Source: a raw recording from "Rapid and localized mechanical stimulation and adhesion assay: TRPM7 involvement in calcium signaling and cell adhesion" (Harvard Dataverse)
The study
The authors vibrate the soft gel beside human umbilical vein endothelial cells (HUVECs) with a glass probe and record intracellular calcium. One series varies the gel coating to alter adhesion; another compares TRPM7 siRNA with non-targeting siRNA.

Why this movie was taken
It is one of many single-field recordings in the coating series, collected to compare conditions. Here the 20 kPa polyacrylamide gel is untreated (no crosslinker, no fibronectin) and no siRNA was used, as read from the file name. Left: DIC. Right: same field, YPet/ECFP ratio of the Cameleon FRET sensor (higher = more calcium); log scale, blue <=1.5, cyan 2.0, green 2.7, yellow 3.7, red >=5. Brightness follows sensor fluorescence; colour in dim areas is unreliable. 40x widefield, 37 °C, about 0.4 µm per pixel (inferred). There are 26 unevenly spaced frames over 0-487 s: every 30 s to 120 s, a gap to 212 s, then mostly every 10 s to 367 s, then every 30 s. The stimulus (about 207 Hz, probe 6 µm from the cell edge, then lifted) falls in the gap and is not filmed; probe position is not logged. Fluorescence was smoothed and background-subtracted, without bleach or drift correction.

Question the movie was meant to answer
Does the calcium ratio differ before and after the stimulus on an uncoated gel, and if so where and when?

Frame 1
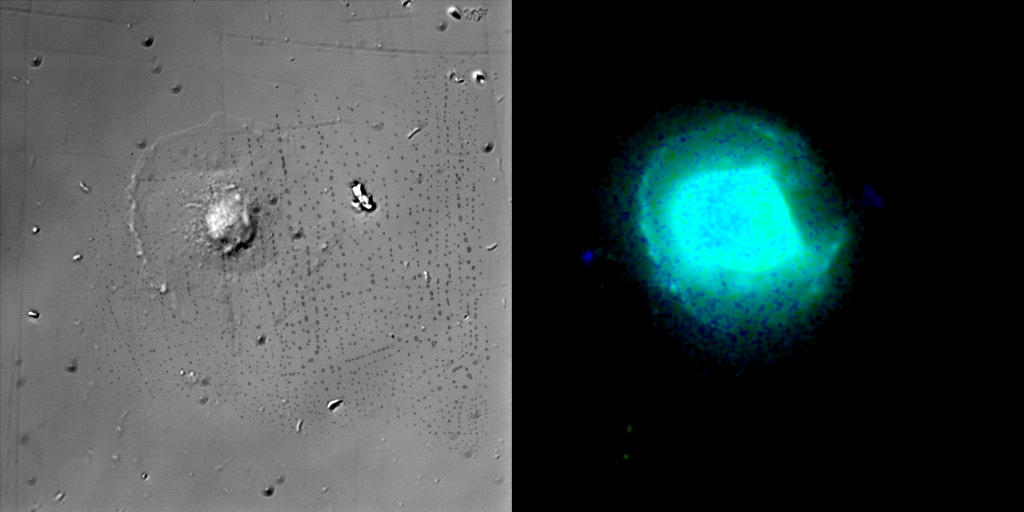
This is a single endothelial cell, of the kind that lines blood vessels and senses mechanical force. It normally holds cytosolic calcium near 100 nM, because pumps push calcium out across the plasma membrane and into the endoplasmic reticulum. Force can open stretch-sensitive channels, TRPM7 being the study's candidate, and the entering calcium may trigger further release from stores. In Cameleon, calcium-bound calmodulin wraps around its target peptide, bringing ECFP and YPet together and raising the ratio.

The experiment asks whether shaking the gel can reach those channels when the gel carries no fibronectin for integrins to grip. Polyacrylamide itself resists cell attachment, so force transfer should be weak. Yet this cell has spread: a thick, granular body, probably holding the nucleus and surrounding organelles, sits within a broad thin lamella with a raised, ruffle-like margin. It probably holds on through adsorbed or self-secreted proteins, though spreading alone does not show strong adhesion.

Before stimulation, the cell body reads a fairly even ratio of about 2, with no local hotspot or wave, consistent with rest. One frame cannot exclude slow oscillation. The mottling in the thin periphery reflects weak sensor signal, so the thicker centre is the baseline to trust.

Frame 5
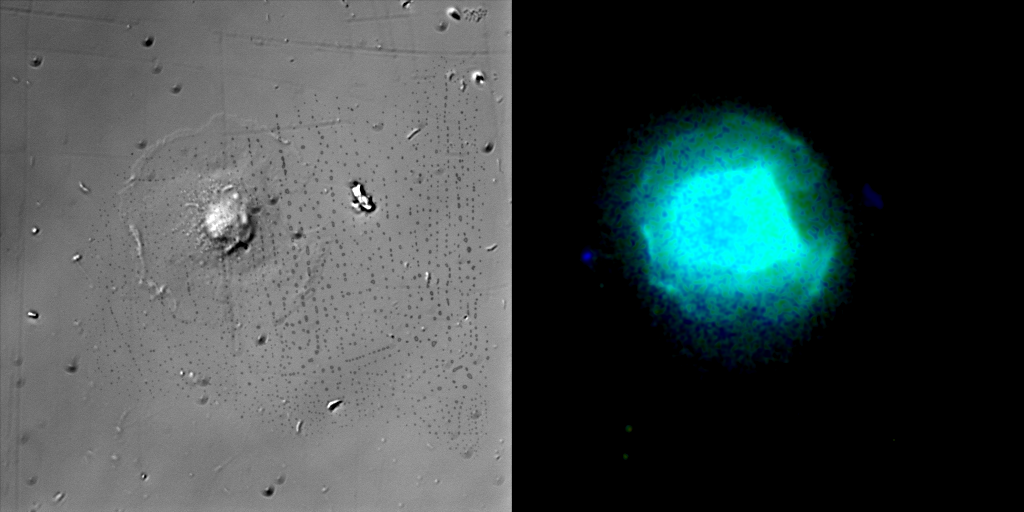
The cell remodels its edge while its calcium stays at rest. Along the lamella's margin, ruffles rise and flatten between frames. The long, almost continuous ridge of the first frame breaks up: short, thick folds form on its upper arc and then flatten, leaving a stout ridge lower on the same side, while folds on the opposite margin also change shape. Rac-driven, Arp2/3-branched actin probably lifts these folds. Ruffling is known to be common where membrane protrudes but gains poor adhesive hold, which would suit an uncoated gel, though coated surfaces also allow it. The outline as a whole barely moves, so the cell is neither crawling nor detaching.

The cell body's ratio stays near 2 without a spike or wave, so ruffling alone does not visibly trigger a calcium transient. Brighter margin folds mainly reflect more sensor-filled cytoplasm, not more calcium. By the stated schedule, this fifth frame falls near 120 s rather than 78 s, making it the last baseline before vibration.

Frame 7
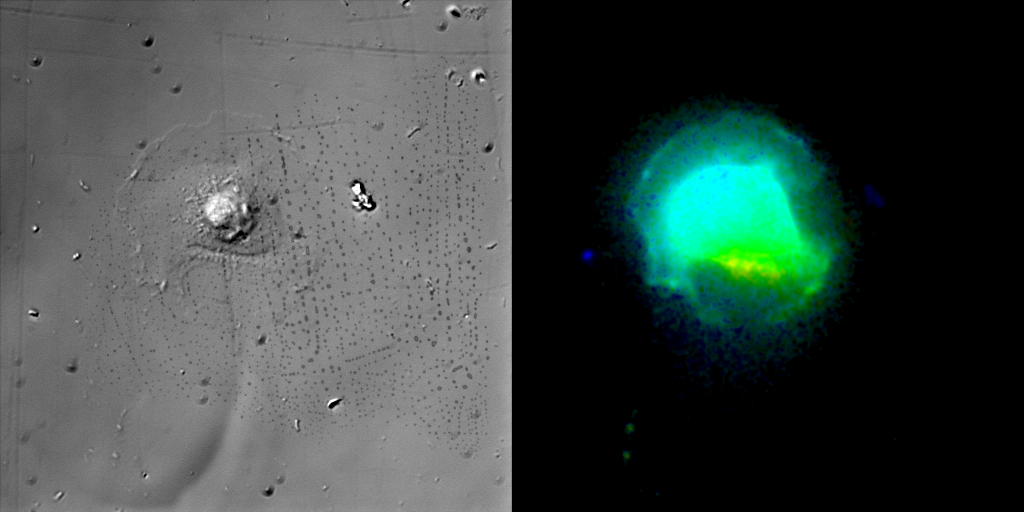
The cell now carries a local calcium rise, and its contents have been driven away from the same flank. By the stated schedule these two frames fall at 212 and 217 s, so the unfilmed vibration lies between them and the last baseline. The ratio reaches about 3.4 in a band along one flank of the cell body, while the far side stays near 2.1. Over the next 5 s the band barely fades, to about 3.3, as the rise extends sideways into the neighbouring lamella and faintly into the body.

A peak this steady suggests that local entry still nearly matches removal, though the true peak may have been missed, and 5 s is too short to tell whether a wave will follow. A curved crease with fine pleats crosses the cell between nucleus and flank. The thick cytoplasm has withdrawn 3-6 µm there, the nuclear region sits about 3 µm farther away, and the edge is still retreating between the frames. The gel or probe probably deformed this side directly and broke weak attachments; calcium-driven myosin contraction could add to the pull. Stretch-activated channels could admit the calcium, but so could a small membrane tear; TRPM7's role cannot be judged here.

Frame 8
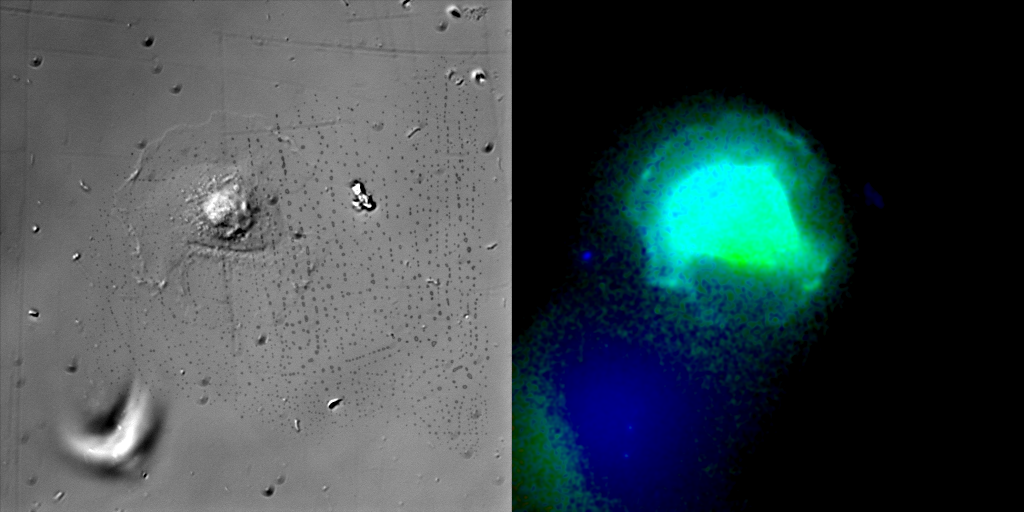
The cell is now clearing the calcium faster than it enters. In the 10 s since the last frame (217 to 227 s on the stated schedule), the flank band falls from about 3.3 to 2.6 and shrinks to a narrow strip along the body's edge, while the far side stays near 2.1. After the almost steady peak of the previous 5 s, this steep drop suggests that entry has largely stopped. The rise fades in place instead of spreading as a regenerative wave. Probably stretch-opened channels have closed or a small tear has resealed, which endothelial cells can do within seconds (PMC9527316), leaving plasma-membrane pumps and SERCA to remove the remainder; decay alone cannot separate these.

Shape does not recover with calcium. The crease persists, and the thick cytoplasm's edge withdraws another 2 µm or so, with the nuclear region following by a little under 1 µm. The cell is still retracting from the disturbed flank, by elastic recoil or by actomyosin pull.

The low-ratio haze beside the cell comes from an out-of-focus object descending toward the gel, and is not this cell's calcium. It could bias the thin lamella, whose apparent fall I would not trust; the stable far side supports a real decline at the body.

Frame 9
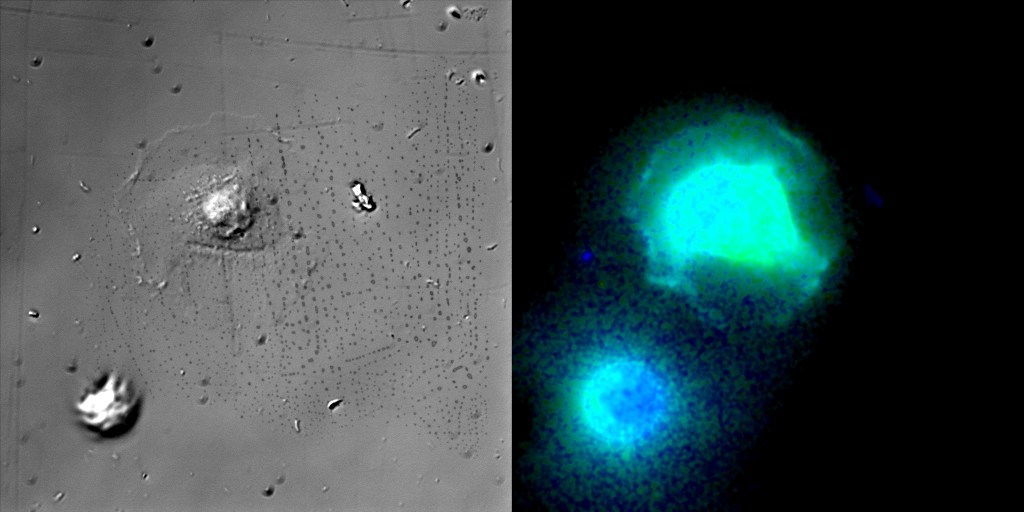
The cell keeps clearing calcium, but more slowly. Over 10 s (227 to 237 s on the stated schedule), the flank strip falls from about 2.6 to 2.3, compared with 3.3 to 2.6 in the previous step. Most of the body reads about 2 to 2.1, with only a shallow slope toward the disturbed flank. The excess roughly halves in each step, as expected when pumps work on a shrinking supply and diffusion evens out the remainder, so no residual leak is needed to explain the slowing, though a small one is not excluded. No second rise appears, so there is no sign yet of oscillation or store-driven release.

The thick cytoplasm's retreat slows as well, to about 1 µm or less in this step, leaving its flank some 8-10 µm behind its line before stimulation. The crease remains.

The object that sank in beside this cell now comes nearer focus as a rough-surfaced fluorescent sphere, probably a loose, rounded cell. Poor adhesion on this gel might explain its detachment, though its origin is unseen. Its side-to-side ratio difference may come from drifting between channel exposures, so I would not read it as calcium signalling.

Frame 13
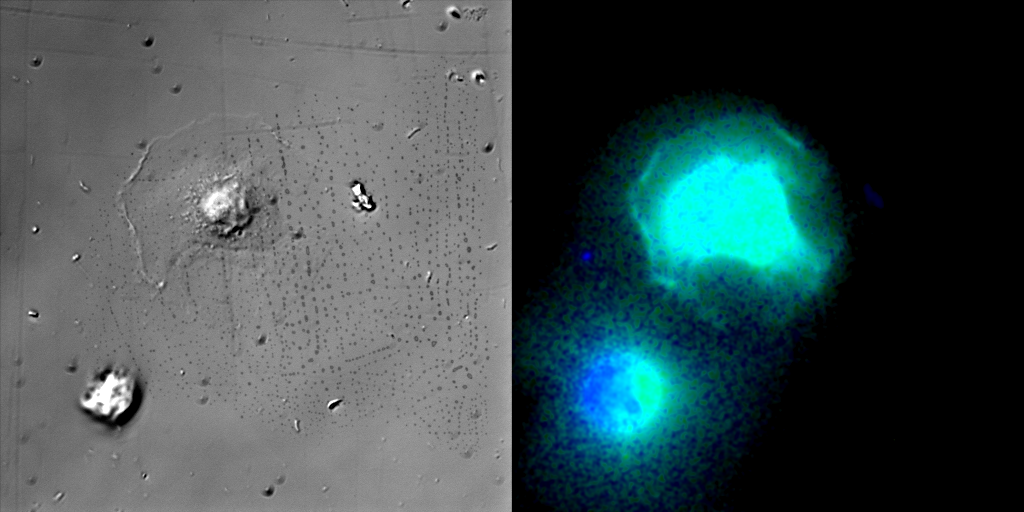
The cell has finished clearing the calcium, but it does not return to its former shape. Over 40 s (237 to 277 s on the stated schedule), the flank strip loses nearly all its remaining excess in the first 10 s, and the body then settles at a nearly even ratio of about 2 to 2.1. It stays there without a second rise, so pumps outpace any residual leak. That favours brief entry that has stopped, whether through channels or a tear that resealed.

The crease fades more slowly and is only faint by the end, so the buckled surface relaxes after calcium does. The withdrawn cytoplasm, however, stays withdrawn: its flank bends into a concave arc as the middle draws back another 1 µm or so while the corner nearer the loose cell spreads slightly outward, and the nuclear region creeps roughly 1 µm farther away. Folds at one end of that flank flatten, and the lateral margin at its other end regains a continuous ruffle. Such arcs usually reflect actomyosin tension between anchored points, so the cell has probably settled into a new contracted shape held at two corners, though passive recoil would look similar.

The loose cell's high-ratio side switches and vanishes between frames while its average stays near 1.9, strengthening the motion explanation.

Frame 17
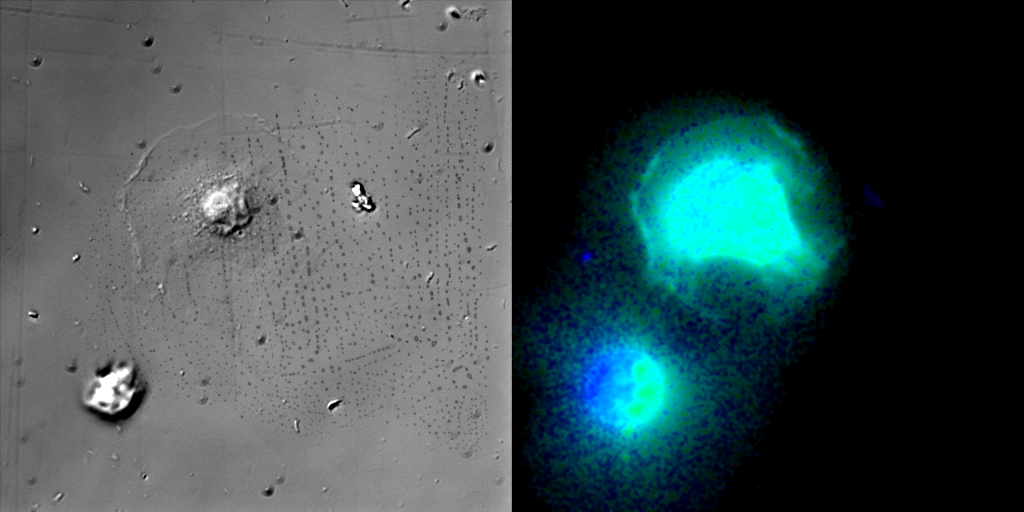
The cell holds its resting calcium level while it goes on reworking its edge. Over 40 s (277 to 317 s on the stated schedule), the body stays near 2, matching its level before vibration, and the once-raised flank shows no second rise. Brief entry thus appears to have ended without starting visible oscillations or leaving a sustained leak; signals shorter than the 10 s sampling could be missed.

Retraction has stalled: the concave arc, its two corners and the nuclear region move by less than about 1 µm, as expected if cortical tension now balances adhesion and cytoplasmic resistance. The cytoplasm makes no move back toward its old line either. Meanwhile the long marginal ridge thins toward the disturbed flank, and its corner fold flattens, while the upper arc stays raised. With calcium flat, this is probably ordinary actin turnover, like the ruffling before stimulation.

The loose cell's paired high and low sides disappear, return along a different axis, then switch again as it shifts, further supporting motion between exposures over calcium signalling.

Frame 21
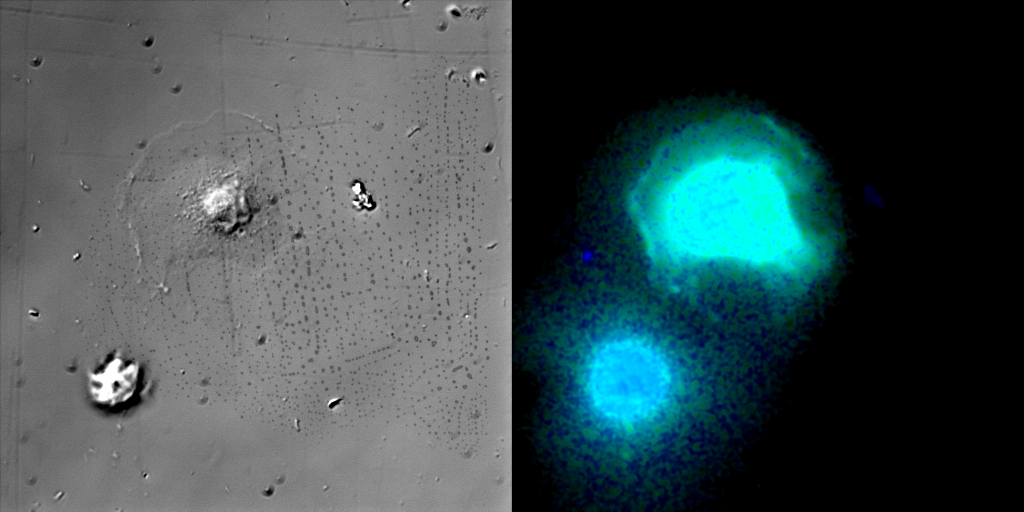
The attached cell stays at resting calcium while its cytoplasm begins to pull in again on the disturbed flank. Over 40 s (317 to 357 s on the stated schedule), the concave arc becomes shallower because its middle holds still while the corners draw back by about 1-2 µm; the thin extension at the corner farther from the loose cell dims, and the nuclear region creeps less than 1 µm farther away. The force balance I proposed was therefore temporary: cortical actomyosin probably kept pulling until weak corner anchors began to slip, though slow passive recoil is possible. The stout marginal ridge also lowers, and the opposite side of the lamella folds anew, consistent with continuing actin turnover.

The body's ratio stays near 2. In one frame it rises by about 3% along the flank while the opposite edge dips, and this vanishes by the next. Because it coincides with the loose cell's strongest split, it is more likely a shift between channel exposures than a calcium transient.

The loose cell then reads almost evenly, near 1.9, supporting motion as the source of its split. Its retained sensor suggests a largely intact membrane, but its lower ratio does not establish lower calcium.

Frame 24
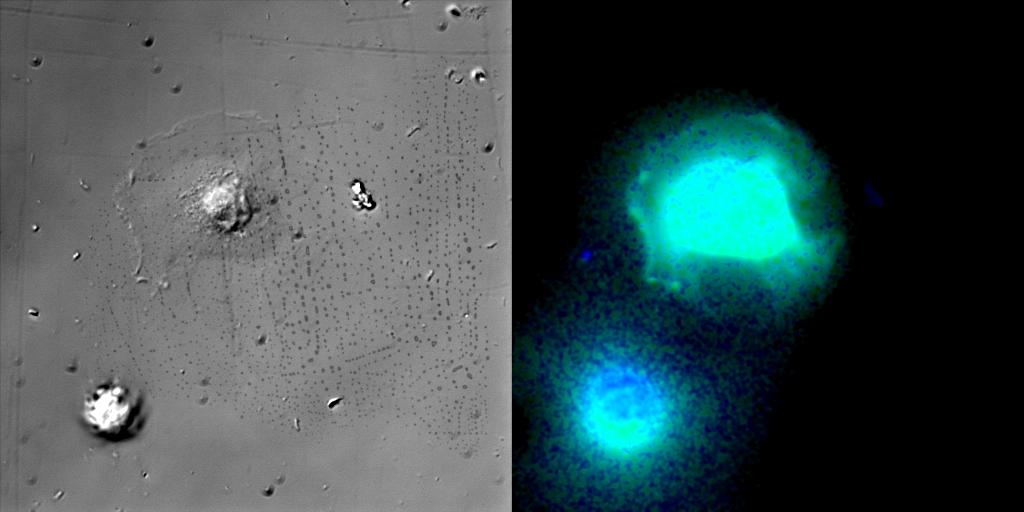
The attached cell relaxes the pull between its cytoplasmic anchors and starts a stronger bout of ruffling, with calcium still at rest. These frames span 70 s (357 to 427 s on the stated schedule). On the disturbed flank, the concave arc flattens and then bows slightly outward as the far corner rounds in by about 3-4 µm, mostly in the last 30 s, leaving only thin cytoplasm there. This continues the anchor slip I suggested: cortical tension probably now rounds the thick body against less resistance, although passive recoil still fits.

The smooth marginal ridge breaks into short, thick folds by 397 s, and a new fold rises at its lower corner by 427 s. This resembles the pre-stimulus actin turnover more than delayed damage.

The body's ratio stays between 2.04 and 2.07, evenly and without a flank hotspot, so neither the slipping corner nor the ruffling visibly involves calcium. The loose cell drifts roughly 10 µm farther away, and its split reappears along a reversed axis, disappears and returns weakly, again suggesting motion.

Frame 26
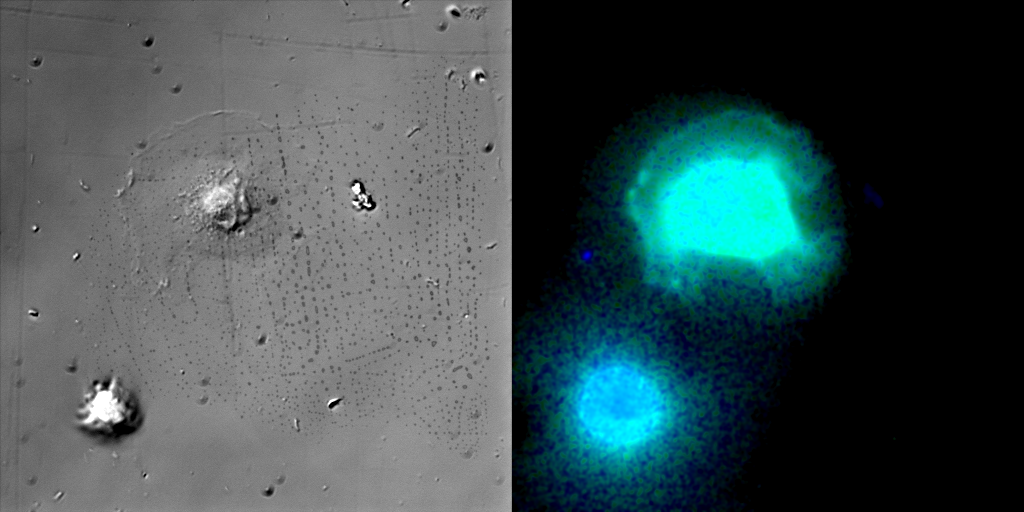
The attached cell ends the recording at resting calcium as its latest bout of ruffling subsides. Over the final 60 s (427 to 487 s on the stated schedule), the short folds along the margin sink from the lower corner upward, leaving one stout fold and a smoother upper arc. Actin there is probably disassembling faster than Arp2/3 rebuilds it, or the unanchored folds have swept back and merged with the cell. The thick body's disturbed flank changes by only about 1 µm and remains some 8-12 µm behind its line before stimulation, with the nuclear region still displaced by 6-7 µm. The mechanical change has thus outlasted the calcium signal by minutes.

The body's ratio holds at about 2.07, within 2% of its level before stimulation. The visible calcium response therefore remains one local, short-lived rise on the disturbed flank. It shows that force can reach this cell without added fibronectin, but not whether channels or a small tear admitted the calcium.

The loose cell changes outline, and its split gives way to a fairly even 1.9, again favouring motion.

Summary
A resting endothelial cell keeps cytosolic calcium low by pumping it out and into the ER, so calcium entering after mechanical force appears as a higher Cameleon ratio until it is cleared. Times here follow the stated schedule. From 0 to 120 s, this spread cell ruffled its margin while its body stayed near 2. After the unfilmed vibration and probe lift, the first frames (212 and 217 s) show a flank band peaking at about 3.4 and 3.3, beside a new crease. The band fell to about 2.6 by 227 s and 2.3 by 237 s, then was almost even with the body near 2.1 by 247 s, without a second rise. Its excess halved roughly every 9 s, as if entry had stopped, leaving pumps and diffusion to remove the rest. Shape did not recover. The thick cytoplasm had already withdrawn 3-6 µm from that flank at 212 s and retreated about 4 µm more by 237 s; the crease faded by about 287 s, but at 487 s the flank still lay 8-12 µm back and the nuclear region 6-7 µm away from its old place. Ruffling rose and subsided again late, with calcium at rest.

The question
The movie answers this partly. The ratio does differ: the body is fairly even near 2 before stimulation (0-120 s), but one flank peaks at about 3.3-3.4 in the first frames afterwards (212 and 217 s, labelled 97 and 117 s). The far side stays near 2.1. By 247 s (labelled 175 s) the difference is essentially gone, and it does not return by 487 s. The onset, true peak and early spread fall in the unfilmed gap. Probe position was not logged, but the raised flank probably faced it: in an earlier study with this kind of device the probe stood on the corresponding side of the imaged cell (PMC3203865), and other recordings of this series show clear rises on that side too. Vibration, lifting, direct contact and membrane tearing cannot be separated, and one uncoated cell cannot show an effect of coating.

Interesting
1. The calcium rise stayed local and faded in place. In HUVECs on fibronectin-coated gels, vibration usually raised calcium across the whole cell, with local responses in 20% of controls; emptying ER stores or blocking phospholipase C made most responses local (PMC3203865). Entry here may therefore have failed to trigger store release, though an earlier wave could have been missed. The series does not tie this simply to coating: one fibronectin-coated cell carried a wave that took about 20-40 s to reach its far side, while another showed only a small local rise. I am confident of the filmed confinement, but not of its cause. Faster imaging through the stimulus, with calcium-free medium, store depletion and a membrane-impermeant dye, would separate entry, release and tearing.

2. The cytoplasm and nucleus moved away from the disturbed flank, fastest while calcium was high, and never came back. Broken weak anchors with elastic recoil could explain this, as could calcium-driven actomyosin contraction. The lasting retraction is clear; the mechanism is a guess. Myosin inhibition, traction microscopy and adhesion markers on coated and uncoated gels would test it.

3. A loose, rounded, sensor-bearing body sank into view after stimulation. It may be a poorly attached cell, possibly dislodged by the probe. Its two-sided ratio pattern kept changing while its average stayed near 1.9, as expected from movement between the two exposures. Its identity is likely but its origin unknown, and its lower ratio need not mean lower calcium. Wider-field filming, a viability dye and simultaneous two-channel imaging with calibration would help.

